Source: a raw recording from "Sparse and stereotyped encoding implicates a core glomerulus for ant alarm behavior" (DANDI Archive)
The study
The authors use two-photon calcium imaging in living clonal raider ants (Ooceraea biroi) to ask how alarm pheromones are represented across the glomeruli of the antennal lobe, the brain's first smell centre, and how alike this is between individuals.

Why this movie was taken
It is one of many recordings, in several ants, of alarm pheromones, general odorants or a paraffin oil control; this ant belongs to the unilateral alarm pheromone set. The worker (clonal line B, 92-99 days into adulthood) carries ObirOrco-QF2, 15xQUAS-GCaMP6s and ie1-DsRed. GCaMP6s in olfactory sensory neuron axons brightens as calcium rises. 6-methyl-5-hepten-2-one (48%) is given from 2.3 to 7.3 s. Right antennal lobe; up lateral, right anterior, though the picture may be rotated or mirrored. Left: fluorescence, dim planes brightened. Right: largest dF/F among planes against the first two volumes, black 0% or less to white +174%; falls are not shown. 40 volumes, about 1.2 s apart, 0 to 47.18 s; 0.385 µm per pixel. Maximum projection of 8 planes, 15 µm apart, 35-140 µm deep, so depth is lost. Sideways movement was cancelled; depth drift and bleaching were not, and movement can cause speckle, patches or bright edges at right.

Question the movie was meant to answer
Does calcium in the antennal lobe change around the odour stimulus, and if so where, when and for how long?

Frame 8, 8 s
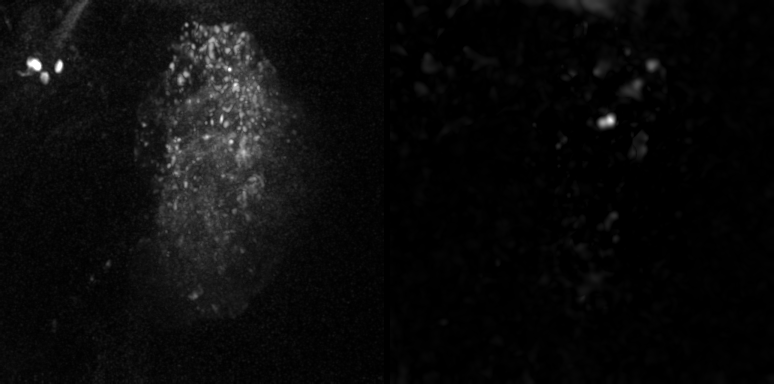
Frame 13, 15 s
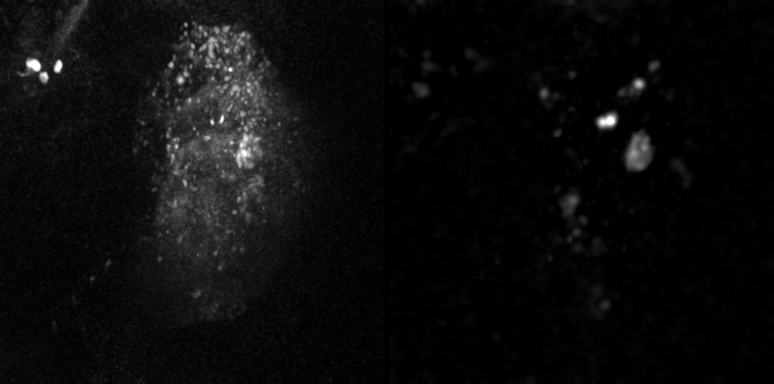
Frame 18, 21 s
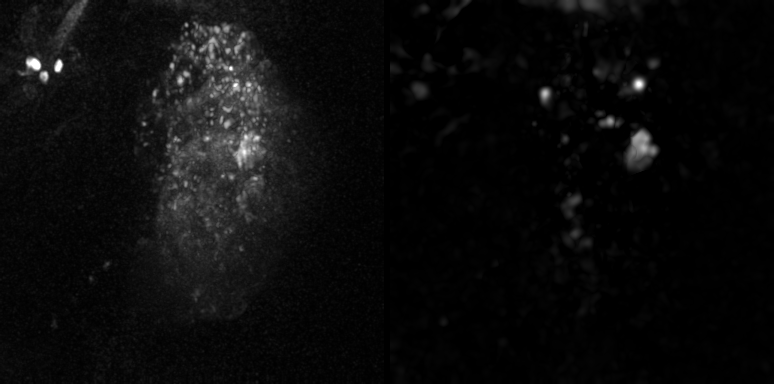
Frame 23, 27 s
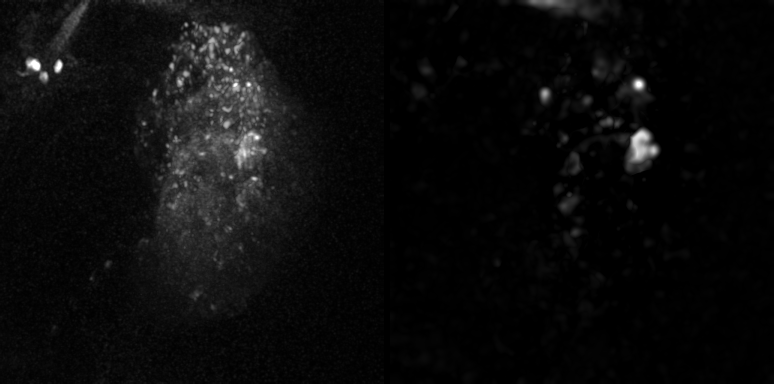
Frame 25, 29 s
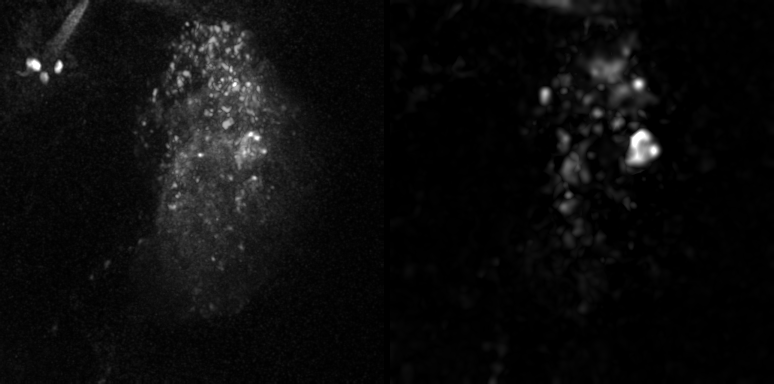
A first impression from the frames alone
One glomerulus-sized group of sensory terminals stays raised for about 40 s after a 5 s pulse of 48% ketone. Seen: the oval is faint at 8 s, clear at 10-12 s, and still the brightest signal at 47 s. It survives every apparent depth change, including 39 s and 44-45 s when most other spots vanish, and the matching terminals brighten in the resting picture. Established: GCaMP6s decays within seconds, so sensor decay alone should not hold this plateau. Inference: receptor neurons may keep firing, the ketone may clear slowly from sensilla or the air line, or calcium may clear slowly from the terminals. An input that outlasts the odour could act as a sustained alarm signal. The notes report the same patch in a second trial, which strengthens the case. Depth drift still contaminates its size.

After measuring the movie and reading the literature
Ant smell-input patch outlasts a brief alarm odour
After a 5-second puff of an alarm chemical, one small patch of smell-nerve endings in an ant's brain brightened slowly, starting about when the puff ended, and was still bright 40 seconds later, for a reason these movies cannot show.

The limits come first. No paraffin oil trial was available, odour at the antenna was not measured, and the planes are merged, so cause and mechanism are untested. What follows is a well-supported observation with an uncertain explanation.

A patch of sensory axon terminals about 13 x 14 um across brightens after a ketone pulse and is still bright at 47 s. No other place in the lobe does this: 0 of 586 translated masks and 0 of 342 discs match it. It starts near odour offset, about 8.5 s, reaches half-height at 12 s and peaks near 22 s. The first reader was right about persistence, but the response is a late ramp and hold rather than something left over from a strong early response.

Depth drift inflates it around 29-38 s. When the tissue returns to almost its earlier depth, the patch is unchanged, 1.75 against 1.76. The maximum projection could still mix planes, but the patch is seen in plain fluorescence, and another ant with almost no drift shows the same (frame-1 correlation 0.94 early and 0.92 late).

A sustained patch is present in 4 of 5 ketone movies, from 3 of 4 ants. The fourth ant gives a weak rise that fades under drift. The same ant's alcohol trial shows no rise, though that site is oddly dim there, so absence is weak evidence. Calling it the same glomerulus across ants is an inference from position.

Is the long tail special to this patch? In the main movie, yes: of six responders found without using late frames, five fall below half and only the patch stays above 75%. This does not generalise. In the ant's second ketone trial 16 of 25 spots stay up, and in the two drifting movies 14 of 25 and 12 of 12 do. Drift may explain this; so may ketone vapour that lingers. I therefore lowered receptor or sensillum persistence to about 50% and raised lingering vapour to about 30%. That 12% ketone in another ant also gives a long response argues mildly against vapour. Sensor decay alone cannot produce a 14 s rise. A behavioural role as a sustained alarm signal is untested.

The kind of event is known. Fly Or42b neurons fire for minutes after half a second of certain odours while other receptors excited by one of those odours do not (PMC4735300), and fly receptor axons show prolonged post-odour calcium (PMC5960692). What remains is the setting: an ant, an alarm ketone, and a slow start. The source paper could not be opened; the group's follow-up analysed responses to frame 40 (PMC11265976), so the authors probably saw long responses.

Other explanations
1. Lingering ketone vapour in the line, chamber or on the cuticle (about 30%). For: concentrated source; many spots stay up in the second trial (16 of 25); a more sensitive receptor follows a fading tail longer. Against: 5 of 6 responders fall in the main movie, and a 12% source in another ant gives a similarly long response (one movie, different ant).
2. Slow calcium clearance or facilitation in the terminals alone (about 12%). For: only axons were imaged. Against: the rise continues about 14 s after odour offset, suggesting continued influx.
3. Depth drift or projection as the whole effect (about 5%). For: drift is present in 5 of the 6 movies and depth is lost. Against: unchanged at matched depth in 3 movies, including one with almost no drift. It does explain the swelling in frames 25-36.
4. A response to the puff or handling rather than the ketone (about 3%). Paraffin oil trials are missing. The one other-odour trial shows no rise, but there 429 of 438 discs were as bright as or brighter than the site relative to baseline, so drift out of view or inhibition could hide a response.
5. GCaMP6s decay alone: excluded by the 14 s rise and known decay in seconds.
6. Use by the animal as a sustained alarm signal: untested.

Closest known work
Nearest: PMC4735300 (opened), Boyle 2016. A 0.5 s pulse of methyl 2-propenoate or methyl propionate makes fly Or42b neurons fire for minutes; two other receptors activated by methyl propionate do not, which the authors use against residual odour. Same: input outlasting a short pulse, receptor-specific. Differs: spikes not axon calcium, fly, strong immediate onset, general odorants. Left as new: an ant, an alarm ketone, axon terminals in the brain, and a slow ramp starting near odour offset.
PMC11265976 (opened): same preparation; 3-hexanone responses in one alarm glomerulus decline more slowly in old ants; differs in odour and claimed duration.
PMC5960692 (opened): prolonged post-odour calcium in fly receptor axons (median 27% of glomeruli), with most positive responses at baseline within a 20 s recording.
PMC4994068 (search result only): high odour intensity gives sustained peripheral responses in fly sensory neurons.
PMC9941220 (opened by keyword): this species' alarm pheromone; nothing on response duration in the passages returned.

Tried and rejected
Depth drift as the full cause: rejected by matched-depth frames. Chance: 0 of 586 masks, 0 of 342 discs. Bleaching: wrong sign. Whole-lobe rise: ring and lobe fall. My first decay controls were chosen because they decayed; I replaced them with spots detected from early frames only, which kept the main-movie contrast but not in the other ketone movies. Seeds in other ants were set by eye on post-stimulus maps, so their ranks are somewhat favoured. The depth index of a check was partly circular and is not used. Projection and display: the maximum over 8 of 33 planes can pick different structures over time and hides depth, and dF/F clips in frames 24-36 and shows no falls; these could distort size and amplitude but not easily a patch also seen in the fluorescence projection at matched depth. Not possible: plane-by-plane tracking, paraffin oil, recovery after 47 s.

